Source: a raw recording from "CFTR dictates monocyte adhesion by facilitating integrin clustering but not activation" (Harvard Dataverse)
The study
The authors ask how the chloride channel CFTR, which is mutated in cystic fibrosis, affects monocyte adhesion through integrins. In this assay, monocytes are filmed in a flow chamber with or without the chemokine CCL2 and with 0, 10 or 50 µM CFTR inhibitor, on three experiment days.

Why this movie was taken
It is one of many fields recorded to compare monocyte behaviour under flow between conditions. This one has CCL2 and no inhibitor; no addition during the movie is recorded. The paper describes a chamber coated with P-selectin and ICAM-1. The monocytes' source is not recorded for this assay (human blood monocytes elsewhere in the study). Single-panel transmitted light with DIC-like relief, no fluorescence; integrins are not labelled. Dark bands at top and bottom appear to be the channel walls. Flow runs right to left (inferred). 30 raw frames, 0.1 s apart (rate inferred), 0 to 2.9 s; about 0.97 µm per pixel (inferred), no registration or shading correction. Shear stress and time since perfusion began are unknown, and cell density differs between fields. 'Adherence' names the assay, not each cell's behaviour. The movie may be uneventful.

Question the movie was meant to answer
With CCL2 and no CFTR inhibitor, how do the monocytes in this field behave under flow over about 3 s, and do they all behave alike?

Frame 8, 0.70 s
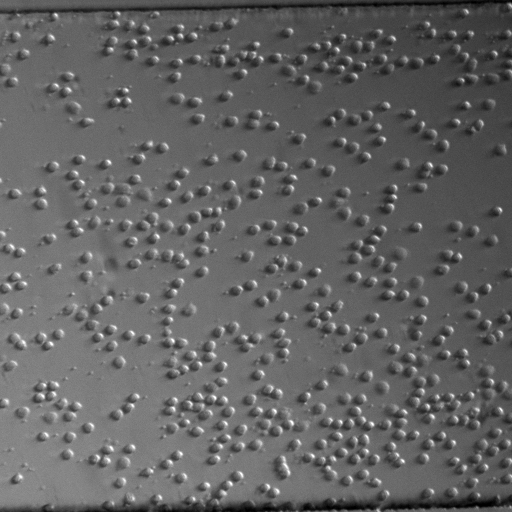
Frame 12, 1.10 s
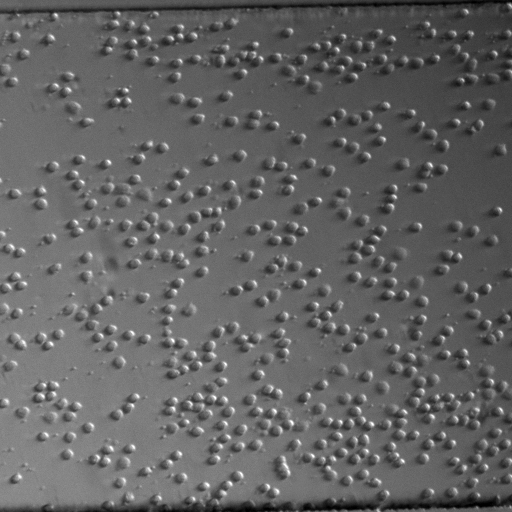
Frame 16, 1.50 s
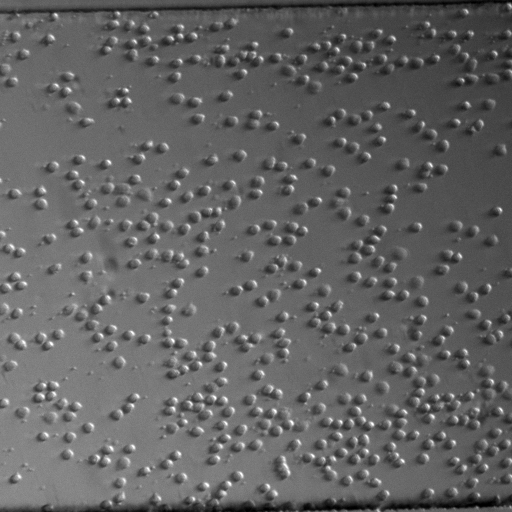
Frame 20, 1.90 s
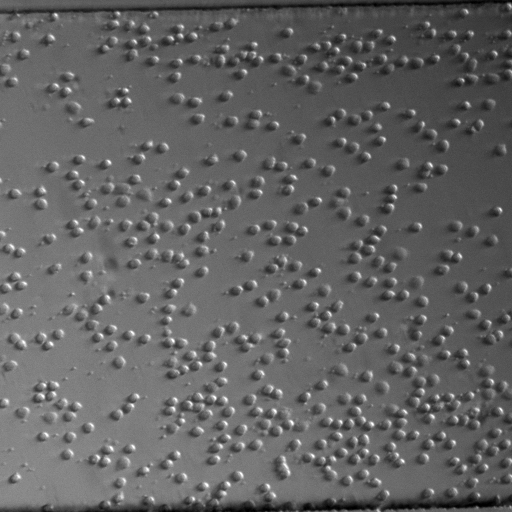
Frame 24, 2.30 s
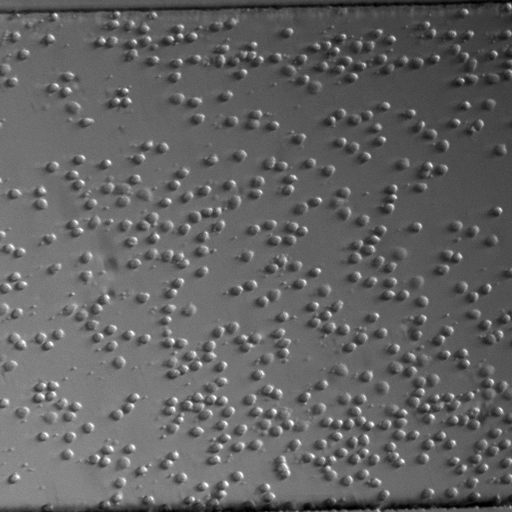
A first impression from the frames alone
A small particle leaves one monocyte and is caught by another downstream. Seen: a particle much smaller than a monocyte comes off a cell's downstream surface, travels about 80 µm at near 400 µm/s and sticks to another monocyte, while both cells hold. A similar transfer occurs later by the other wall (2.1-2.5 s). Known: platelet P-selectin binds monocyte PSGL-1. Inference: a platelet, microparticle or membrane fragment may be passed between adherent monocytes, which could carry adhesion molecules or signals from cell to cell. Two transfers in 3 s suggest they may not be rare, but passing debris that lodges by chance is possible.

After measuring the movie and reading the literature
Tiny particle hops between two held monocytes
In one flow-chamber movie crowded with stuck monocytes, one speck much smaller than a cell creeps along a cell, is swept about 80 µm downstream within about 0.3 s and lodges on or beside a second cell, a meeting that crowding alone makes likely.

The cause of this event cannot be tested in these data: nothing is labelled, and there is no P-selectin or PSGL-1 block and no bead control. What can be tested is whether the event happened, and it did, once in full.

Almost all monocytes in this CCL2 field are held. Many specks far smaller than a cell lie among them. One sits at the downstream flank of a held monocyte and creeps about 3 px downstream from frame 4 to frame 12. In frame 13 it is gone. Streaks in frames 13, 14 and 15 run on from one another to the left and slightly down; they are weak in the middle of the path. In frame 16 the speck stands at the flank of another monocyte about 80 px away, and it stays to the end, creeping 7 px more. Neither cell moves by more than 0.08 px, and the field does not drift. The speck therefore did not merely pass over the first cell.

Of four candidate hops, this is the only complete one. The reader's second transfer, by the lower wall, shows release and flight but ends at a bright, moving cell where capture cannot be resolved. A third has no resolved flight, and a fourth has no known source.

Could the processing have made it? The speck is visible in the raw frames at both ends. The streaks need a subtraction, but they appear in single frames, not in an average. The projection is a real limit: on a flat image the speck may rest on the coated floor beside a cell and not on the cell.

The layer is crowded. On a straight-line, flat model, an 80 px path from a random cell meets another about nine times in ten, so no targeting is needed. Against the idea that touching means sticking, the speck passed two cells within 8 px of their centres before it stopped. Slow creep at both sites suggests some adhesion. A platelet is the natural guess, from established knowledge; a fragment or debris is not excluded.

No full transfer was found in five other movies, but only two were examined candidate by candidate, and moving cells hide such events. No effect of CCL2 or CFTR inhibitor can be judged.

The dataset record mentions nothing like it; the paper could not be opened. The nearest opened work notes platelets that briefly touch adherent leukocytes (PMC4859536). What remains is one tracked hop of an unidentified particle, most likely passive carriage and re-lodging. Labelled platelets, a block and inert beads of equal size would decide.

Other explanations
Percentages are judgements; 1–3 concern identity and overlap with the best explanation.
1. Platelet held by P-selectin and PSGL-1. For: small, creeps at both sites, held 1.4 s, many similar specks in the field. Against: no label, no block, size not measured. About 45%.
2. Membrane fragment or broken tether. For: leukocytes form tethers on P-selectin (known). Against: compact, source cap unchanged. About 20%.
3. Inert debris lodged mechanically. For: meeting a cell is expected by chance. Against: continued slow creep under flow while retained. About 30%.
4. Particle passing over the source cell: rejected, since it was tracked there f4–f12 (0.8 s).
5. Two unrelated particles: unlikely (about 3%), because streaks in three successive frames join loss to gain, though they are weak in the middle.
6. Held on the coated floor next to the cells, not by the cells: not excluded; about 25%, independent of identity.
7. Regulated delivery from cell to cell: no evidence; about 3%.

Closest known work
Nearest opened: PMC4859536 (passages), platelets guiding leukocytes in venules; its discussion mentions platelets that only transiently interact with adherent leukocytes. Same: brief platelet contact with adherent leukocytes under flow. Differs: in vivo, platelets identified, no hop between two leukocytes in the passages read. Left as new: one tracked hop of an unidentified particle between two held monocytes.
PMC12867151 (passages opened): neutrophils need platelets through P-selectin and PSGL-1 in a microfluidic chamber. Differs: platelets bound to substrate first; no transfer in the passages read.
Not opened, abstract beginnings only: PMC6828708, adherent neutrophils shape flow and promote platelet aggregation; PMC4928115, tether breakage in rolling neutrophils, relevant to the fragment rival; PMC6746844 and PMC3192052, platelets change monocyte behaviour, relevant only to possible consequences.

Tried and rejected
- Automatic counts of arrivals and departures: swamped by cell-edge motion; no rates claimed.
- Streak detector across movies: flags event A but many moving-cell edges too; not a rate comparison.
- Apparent drift in the other movies: probably moving cells; not used.
- Joining (300, 456) to (218, 461): flight at noise level; left as inferred.
- Searches for platelet hand-off between leukocytes: no direct match in titles or abstracts; a last search on neutrophil-derived fragments was refused.
- Not done: particle size measurement, count of specks arresting on bare floor, and inspection of single candidates in three other movies.

